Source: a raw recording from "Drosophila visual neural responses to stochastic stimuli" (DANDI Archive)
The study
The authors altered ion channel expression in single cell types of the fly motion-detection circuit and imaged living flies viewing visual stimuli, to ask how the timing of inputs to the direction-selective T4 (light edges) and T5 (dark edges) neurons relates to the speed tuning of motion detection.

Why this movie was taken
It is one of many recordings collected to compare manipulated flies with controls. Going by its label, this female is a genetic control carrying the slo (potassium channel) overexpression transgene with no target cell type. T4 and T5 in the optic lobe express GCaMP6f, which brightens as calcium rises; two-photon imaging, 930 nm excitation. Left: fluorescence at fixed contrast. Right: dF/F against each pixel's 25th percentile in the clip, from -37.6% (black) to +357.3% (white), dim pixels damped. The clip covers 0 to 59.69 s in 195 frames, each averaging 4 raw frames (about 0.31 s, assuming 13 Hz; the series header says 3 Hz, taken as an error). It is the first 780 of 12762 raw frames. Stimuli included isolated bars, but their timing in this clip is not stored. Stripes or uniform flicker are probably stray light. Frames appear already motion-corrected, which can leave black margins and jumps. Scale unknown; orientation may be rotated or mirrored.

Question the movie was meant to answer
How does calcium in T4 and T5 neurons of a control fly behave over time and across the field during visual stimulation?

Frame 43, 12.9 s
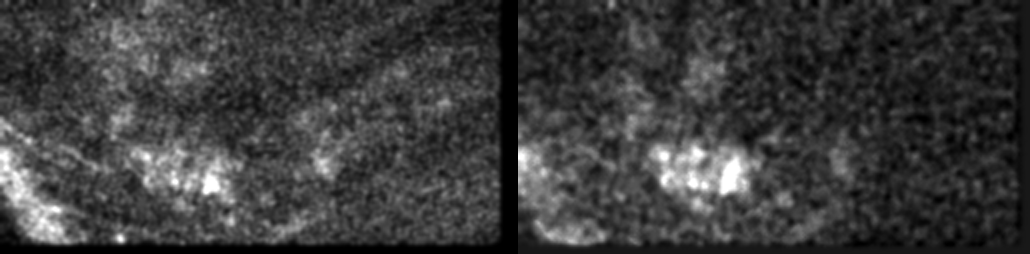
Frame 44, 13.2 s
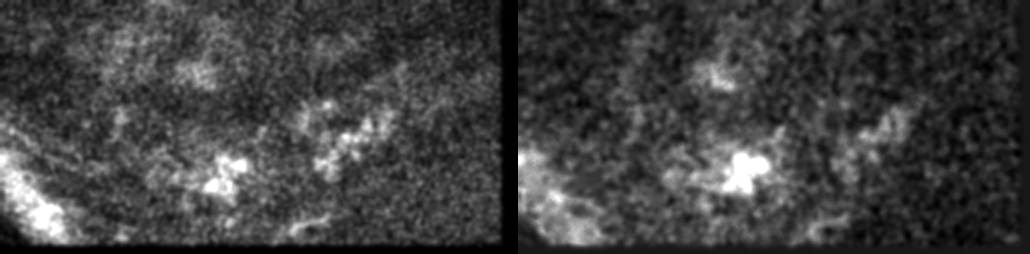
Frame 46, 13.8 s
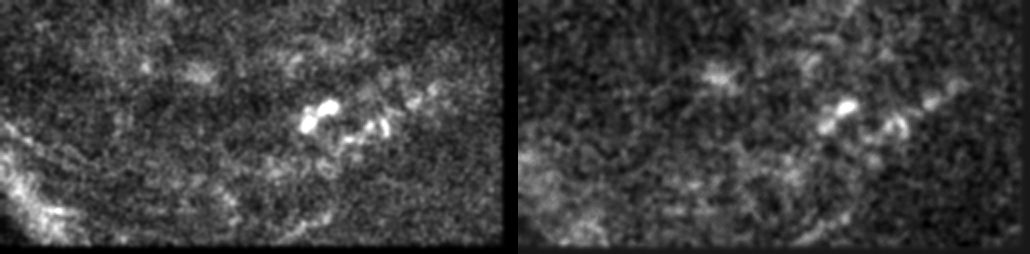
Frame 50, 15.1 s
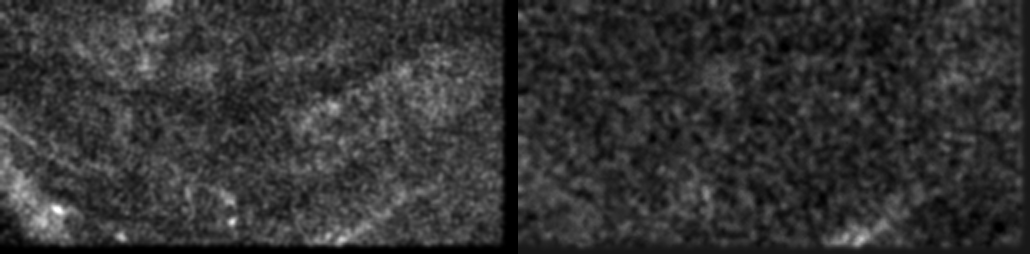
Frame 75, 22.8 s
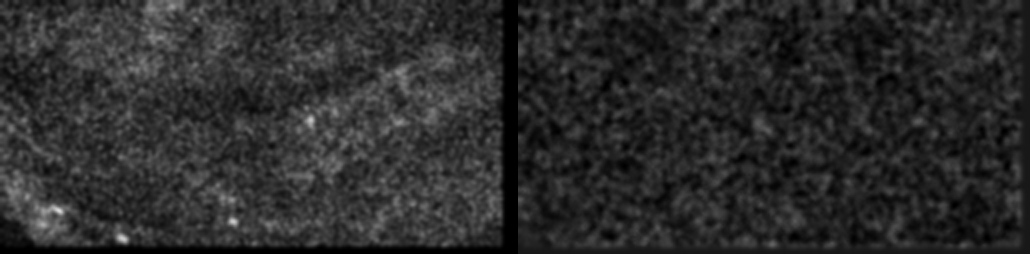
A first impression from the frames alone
Overall order of recruitment reverses between successive 24.6 s cycles. Seen: the first light-phase bout starts near the dense corner and ends at the far band (12.0 to 14.2 s) and tissue-edge bundle (15.4 s). The dark-phase bout that follows starts at the edge opposite the corner (24.0 s) and ends in the far neuropil and far corner (26.5 s). In the next cycle both bouts start at the far side: edge bundle and far neuropil at 33.8 s, ending in the chain facing the corner at 36.6 s; far neuropil at 47.4 s, ending at the edge clump at 49.2 s. The edge bundle is last in one light bout and first in the next. At 59.1 to 59.7 s activity again moves away from the corner. Inference: the cycles may alternate opposite motion directions, each shown as a light then a dark edge, giving a true period near 49 s. The away-going handover at 34.5 to 35.1 s does not fit and suggests a second layer, a second edge or randomised order.

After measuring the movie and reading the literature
Activity sweep reverses direction from one cycle to the next
In a living fly's motion-sensing brain region, a wave of activity sweeps one way in one cycle and back, largely along a neighbouring strip, in the next, as expected if light and dark edges moved first one way and then the other.

What could not be tested comes first. No stimulus log is stored, the source paper could not be opened, no movie without stimulus exists here, and the clip holds each direction only once per polarity. Cause and period are therefore inferred.

T4 and T5 neurons each watch a small patch of the visual field, and their terminals keep the order of those patches. If an edge moves across the eye, calcium should travel along the array; if it moves back, calcium should travel back, in cells tuned to the opposite direction. The movie appears to show this.

The reversal is real in this fly: 4 of 4 narrow fronts have the reported direction. The light front at 12.0-14.2 s and the dark one at 24.3-26.5 s run outward; those at 35.4-36.9 s and 47.7-49.2 s run back. Quiet stretches give nothing, an injected front is recovered and an injected flash yields no sweep. With windows fitted to the front by eye, light times form a near-exact mirror (SD 0.15 s); with fixed windows it is looser (0.40 s).

The sweep does not simply replay the same tissue backwards. Outward and return fronts are centred on neighbouring strips, and the dark pair shares no strongly active pixel. The light pair, however, shares more pixels than chance. The same pixels tend to prefer the same direction for light and dark in 5 of 6 flies. This fits adjacent lobula plate layers with opposite tuning, known for both cell types, with some mixing.

Each light bout also begins with activity that, in this fly, runs outward in 3 of 3 cycles, though one unfiltered test is weak. It accounts for the handover the reader could not place, and removes the last second of the clip as support for alternation. Other flies show no consistent sign for it. The edge bundle's swap from last to first is also poorly supported.

Among five other flies, three show the right sign on all four bouts, two of them significantly each time; other3 and other6 are not clean. The CT1-manipulated fly shows the pattern, so it is not tied to controls.

Opposite edge directions remain the best account. Edge stimuli are used to identify T4 and T5, and retinotopy and layer tuning are established. The result is sound for this clip, expected, and scored low.

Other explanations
1. Spontaneous travelling wave alternating in direction. For: nothing specific. Against: right signs at similar clock times in 4 of 6 flies. About 3%. Needs a no-stimulus recording, not available.
2. Static bars or flashes in changing order. For: session label mentions isolated bars; the fixed-window mirror is loose. Against: continuous fronts, same order in 4 of 6 flies. About 7%. Needs the stimulus log, not available.
3. Motion, display or averaging artefact. Against: see controls; residual shift at most 1.3 px, whereas fronts cross over 100 px. It may explain other3 and part of other5 and other6. About 2% for the main movie.
4. The same cells run in reverse without direction selectivity. For: light pixels shared above chance in 5 of 6 flies; 10-28% of direction-chosen pixels prefer the wrong light bout in the main movie. Against: 0 shared dark pixels here. About 10% as the main account of the strips, more as a partial contribution.
5. Early non-reversing part: response to light onset, vertical-motion layers, or other T4/T5 arbors. Onset favoured at about 50% because background rises near that time; not resolved.

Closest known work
Nearest: PMC5582866 (opened): T4/T5 in each lobula plate layer share one preferred direction; layer 1 front-to-back, layer 2 back-to-front; selectivity about 0.8 with ON and OFF edges. Same: neighbouring strips with opposite direction, shared by light and dark. Differs: amplitudes, not order of recruitment.
PMC8769539 (opened): GCaMP6f in T4/T5 terminals, moving ON and OFF edges, retinotopic tuning map. Differs: no reversing sweep in the passages read.
PMC13211874 (opened): T4/T5 recordings begin with ON and OFF edges in four directions to pick terminals. Differs: other laboratory, 20 degrees/s.
PMC10522332 (opened): T4/T5 regions identified by light against dark edges, 270-degree screens.
PMC5047565 (opened): cardinal gratings activate specific sublayers.
PMC6797552 (opened): columns keep visual-field order into the lobula plate.
What is left as new: only that this clip displays the expected sweep directly; no new biology.

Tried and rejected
Could not be run: alignment to a stimulus log, the remaining 11,982 raw frames, and a no-stimulus control; all three are needed for the cause and the period. Plane fit of raw peak time: diluted by the early component and slow background. Tile permutation p values: too optimistic, replaced by columns. Narrowed windows chosen by eye: they tighten the mirror, so fixed-window values are given beside them; with fixed windows the mirror holds in other2 (SD of sum 0.23 and 0.11 s) and other5 (0.28 and 0.35 s), is loose in other4 (0.82 and 0.57 s), and fails in other6 (rho -0.30 and -0.03) and the dark pair of other3 (-0.05). Low-percentile pixels as a stimulus-light log: contaminated, qualitative only. PROJECTION, AVERAGING, EXCERPT: the movie is a single plane, and averaging 4 raw frames limits timing to 0.31 s; the injected simultaneous flash shows this analysis does not create a sweep. Averaging cannot produce fronts lasting 1.5-2 s with opposite signs. The excerpt does limit the claim: it contains each direction once per polarity, so alternation as a rule is not shown. dF/F scaling was not used; the left panel was.

